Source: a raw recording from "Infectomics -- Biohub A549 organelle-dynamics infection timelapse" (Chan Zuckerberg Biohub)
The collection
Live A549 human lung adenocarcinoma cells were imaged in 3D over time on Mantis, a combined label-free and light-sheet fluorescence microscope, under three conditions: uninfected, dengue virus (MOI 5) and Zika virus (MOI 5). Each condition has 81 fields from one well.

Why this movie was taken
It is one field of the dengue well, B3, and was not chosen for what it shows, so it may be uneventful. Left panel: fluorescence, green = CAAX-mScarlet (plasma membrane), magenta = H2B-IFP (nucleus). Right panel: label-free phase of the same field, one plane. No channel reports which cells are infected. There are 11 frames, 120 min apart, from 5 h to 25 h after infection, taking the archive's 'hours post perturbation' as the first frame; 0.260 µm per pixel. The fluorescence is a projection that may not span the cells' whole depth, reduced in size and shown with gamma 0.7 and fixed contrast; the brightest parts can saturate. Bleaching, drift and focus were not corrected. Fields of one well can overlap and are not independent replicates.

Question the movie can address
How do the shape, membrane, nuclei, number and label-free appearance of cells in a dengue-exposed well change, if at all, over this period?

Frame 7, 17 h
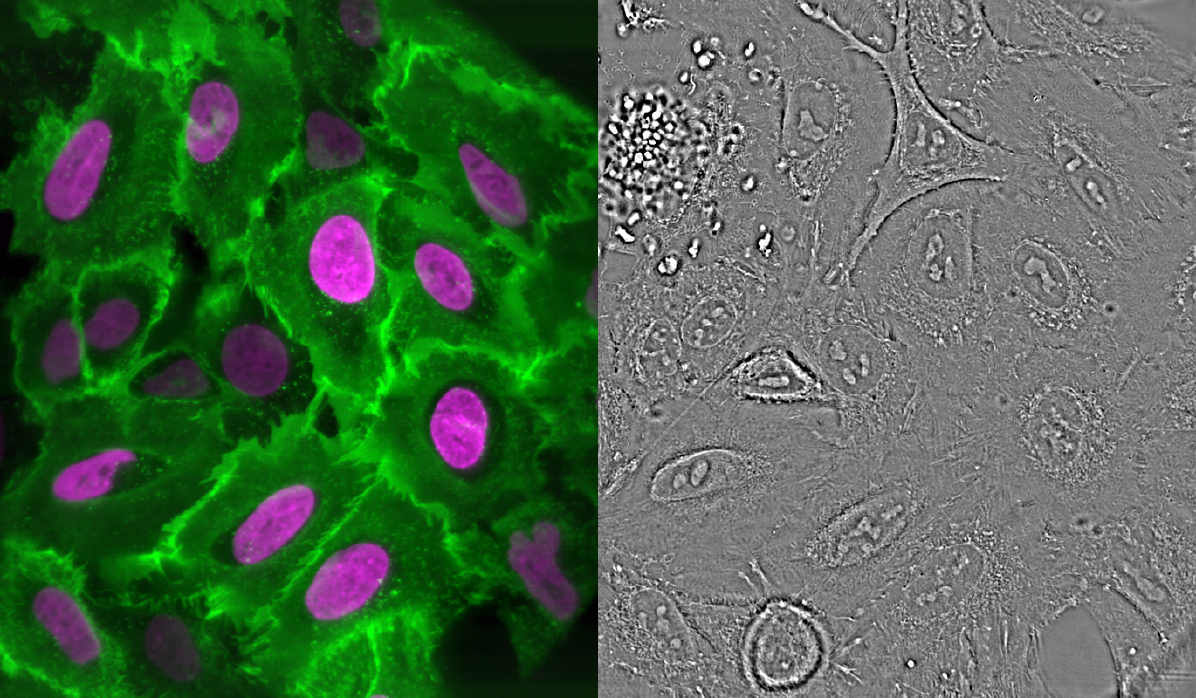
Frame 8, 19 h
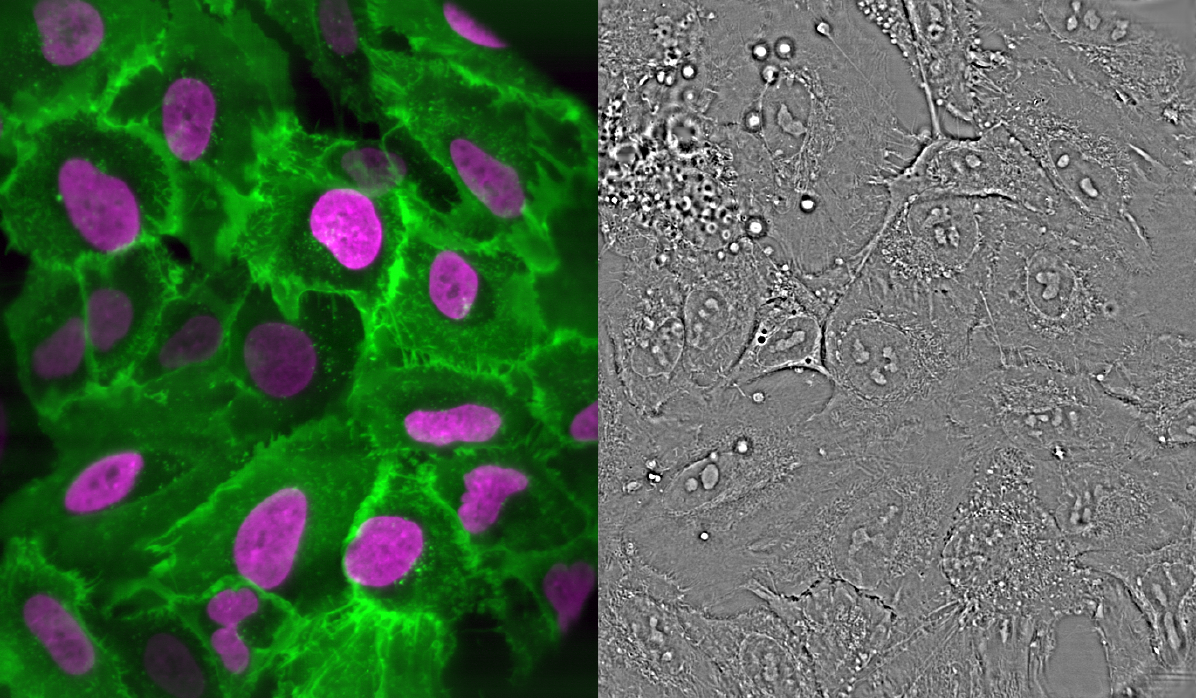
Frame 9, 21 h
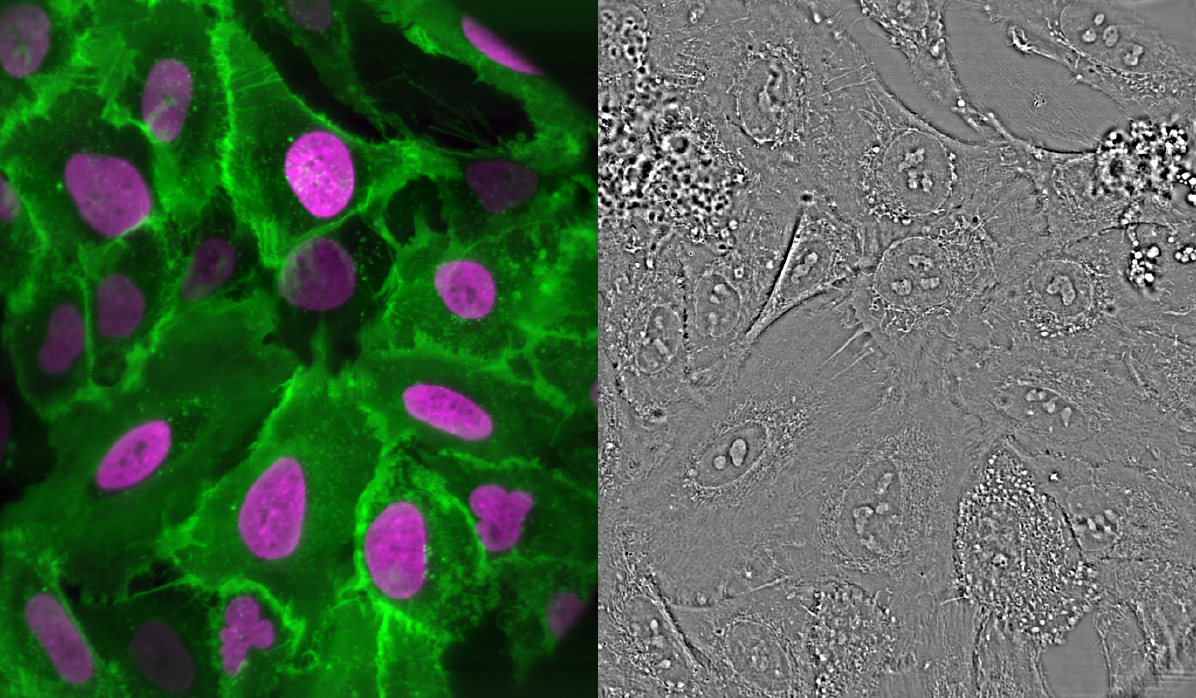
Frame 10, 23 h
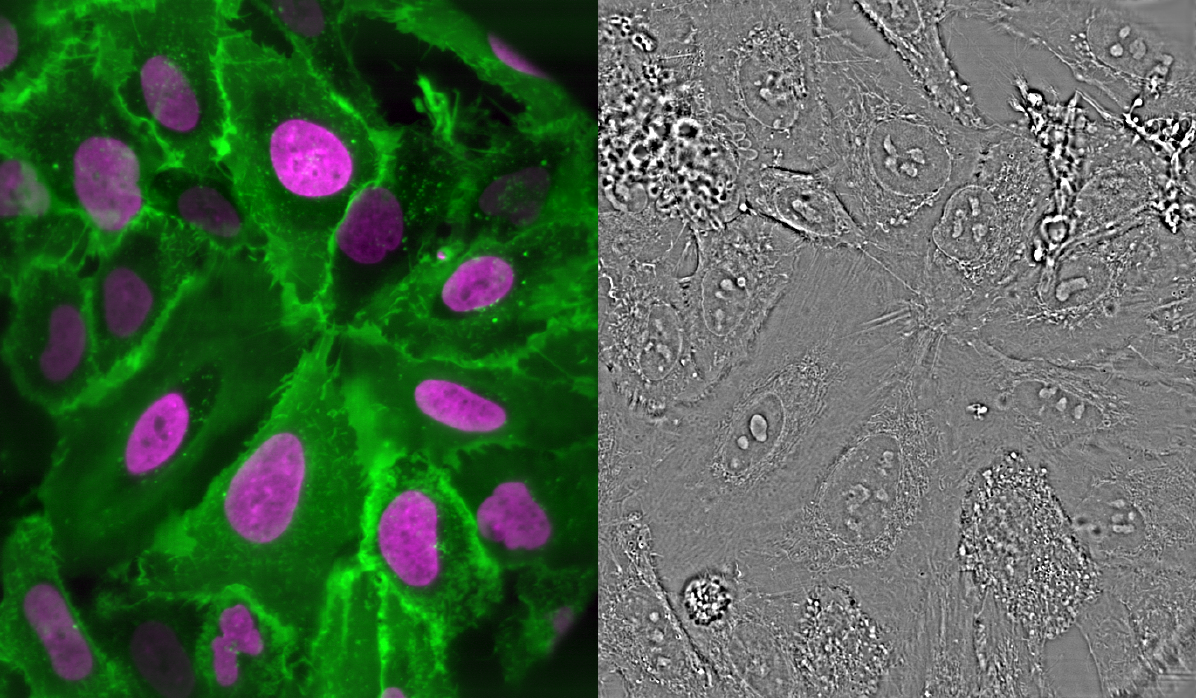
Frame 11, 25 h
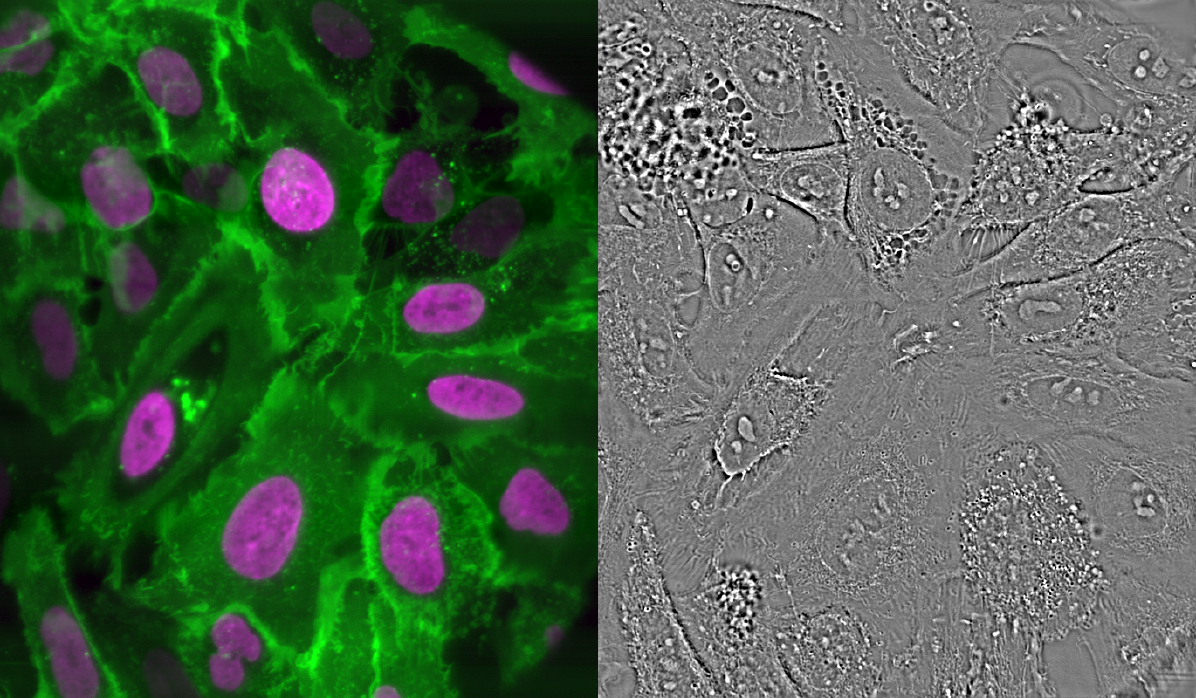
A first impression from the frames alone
Abrupt vacuole-like packing of the cytoplasm around an intact nucleus. Seen: at 23 h the cell has fine cytoplasm; at 25 h thin-walled dark bodies a few micrometres wide crowd around the nucleus, while the nucleus stays smooth with nucleoli and the cell stays spread. According to the notes, such cytoplasm was found at 25 h in three dengue fields and in none of three uninfected fields. Known: flavivirus-related and ER-stress programmes can swell ER or endolysosomes into vacuoles. Inference: this may be an early, non-lethal effect of exposure, faster than the sampling. Infection of this cell is not shown, and engulfed or adhering debris remains possible.

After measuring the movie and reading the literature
Bubbles briefly fill cells in dengue-exposed well
About a day after dengue virus was added, a few lung cells filled with bubble-like compartments between two pictures taken two hours apart, and in two of these cells the bubbles were gone two hours later; nothing like it was seen in two uninfected fields.

What could not be tested comes first: no label shows infection or organelle, only one phase plane is shown, each condition is one well, and cell calls were made by eye without blinding.

The first reader saw a cell whose cytoplasm seemed to fill with vacuoles between 23 and 25 h while its nucleus stayed healthy. The pixels bear this out. The same nucleus can be followed through the last four frames; its surroundings are fine until 23 h and packed with thin-walled polygons about 1-3 µm wide at 25 h. A dark-compartment score rises from 2.8% to 13.9%, the highest of 928 nucleus-frames, while nuclear area hardly changes. The bodies lie mostly within the cell's membrane outline, and neighbours do not change with it.

Other fields add reversal. In B3_000000 one cell is normal at 21 h, crammed with compartments at 23 h and normal at 25 h, while its neighbour has just become vacuolated. In B3_006007 another cell fills and clears over the same hours, and at least three more are vacuolated at 25 h. Both whole cells clearly vacuolated at 23 h therefore cleared, 2 of 2; a third, cut by the field edge, is unclear. At least five cells first vacuolated at 25 h, including the first reader's, cannot be followed. So this is at least sometimes a passing state and need not be the start of death. A depth change in the single plane could mimic clearing, but sharp nucleoli and in-focus cytoplasm argue against it.

None of two uninfected fields showed it by eye. The automatic score alone does not prove the difference: debris and granular cells also score high, one vacuolated neighbour scores only 5.1, and condition medians overlap. The Zika field shows large perinuclear spaces instead. A link with dengue exposure is plausible; a link with infection of these cells is untested. Endoplasmic reticulum is my slight preference; endolysosomes loaded with material from dying neighbours are a serious rival, as is stress in that well.

Virus-induced vacuolation is well known. The nearest opened papers are BK polyomavirus, with transient and focal endolysosomal vacuoles, a review of Zika's ER-derived vacuoles ending in death, and dark perinuclear ER-derived ovals in Japanese encephalitis. What may be new is fast filling and clearing in a dengue well, in two cells; the main Zika paper could not be opened, and the record has no paper. Deciding test: imaging every few minutes from 20 h, full depth, with ER and LAMP1 markers and a viral reporter, in replicate and mock wells.

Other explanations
1. Endolysosomal or macropinocytic swelling from heavy uptake, including material from dying neighbours. For: debris or rounded cells lie near several vacuolated cells, and BK polyomavirus gives focal, transient vacuolation around lysed cells. Against: little CAAX on walls (weak); upper-left cells of B3_006007 have no obvious debris clump. About 35%. 
2. Osmotic, medium, light-dose or other stress in the dengue well alone. For: one well per condition and all clear cases in the last two frames. Against: different cells are hit at 23 and 25 h and most neighbours are spared. Not excluded; about 25%. 
3. A change of depth seen in a single phase plane. For: only one plane is shown and the z-stack was not available. Against: nuclear outlines and nucleoli are sharp before and after, cleared cytoplasm shows in-focus fine structure, neighbours do not change together. About 8% for clearance, 2% for existence. 
4. Debris lying on the cell. Against: thin-walled polygons fill cytoplasm and spare the nucleus. About 4%. 
5. Start of paraptosis-like death. Against: two cells recover; the main cell's fate is unseen. About 10% for that cell. Rivals overlap and do not sum to 100%.

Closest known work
Nearest opened for reversibility: PMC11581322, BK polyomavirus in kidney epithelial cells: transient endolysosomal vacuolation, mainly reversed by 36 h, and focal, seemingly transient vacuolation around lysed cells. Same: virus, living epithelial cells, label-free, reversible, patchy. Differs: virus, cell type, very high dose for the early wave, identified organelle. Nearest opened for flavivirus: PMC6971992, review citing Monel 2017 for extensive ER-derived vacuoles in Zika-infected cells by time-lapse and EM, ending in paraptosis-like death. Differs: Zika and death, not dengue and clearance. Monel 2017 itself (PMC5470047, id from memory) could not be opened. PMC11496782 (opened): Japanese encephalitis virus in Vero cells, large dark perinuclear ovals in phase contrast identified as ER-derived convoluted membranes; not described as packed compartments that come and go. PMC9640912 (opened by keyword only): live ER reporter in dengue infection; hits gave only methods text. PMC8121593 (abstract only): dengue exposure vacuolates monocytic phagocytes in whole blood. PMC9267113 (abstract only): a drug vacuolates A549, so the line does this without virus. Left as possibly new: filling and clearing within about two hours each way in epithelial cells of a dengue well, seen in 2 cells.

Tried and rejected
First detector (dark blobs of any size) failed: granular control cytoplasm scored as high as vacuoles, and total counts were higher in controls than in dengue fields. Stricter whole-field thresholds found clear cases but also debris. The nucleus-centred score ranks the main cell first and finds the two recovering cells, but debris and granular edge cells score 8-12 too, including dengue frames before 23 h (main frame 6, 11.8; main frame 8, 11.6; B3_006007 frame 9, 10.4) and Zika (11.1). It misses cases clear by eye: the B3_000000 neighbour at 25 h scores only 5.1, and the highest B3_006007 score at 25 h is 8.4, below the control maximum of 8.8. So cell calls rest on unblinded inspection. The top 16 control hits were granular cytoplasm, cell edges or retracting cells, none with packed polygons. Controls were viewed whole in 8 of 11 frames each; frames 2, 4 and 6 were checked only through the detector. Nuclear area rises in the clearing cells (4871 to 5566 px; 2501 to 2966 px), so the nucleus is not strictly constant. Zika field: giant crescent-shaped perinuclear spaces that change shape from 21 to 25 h, a different form.

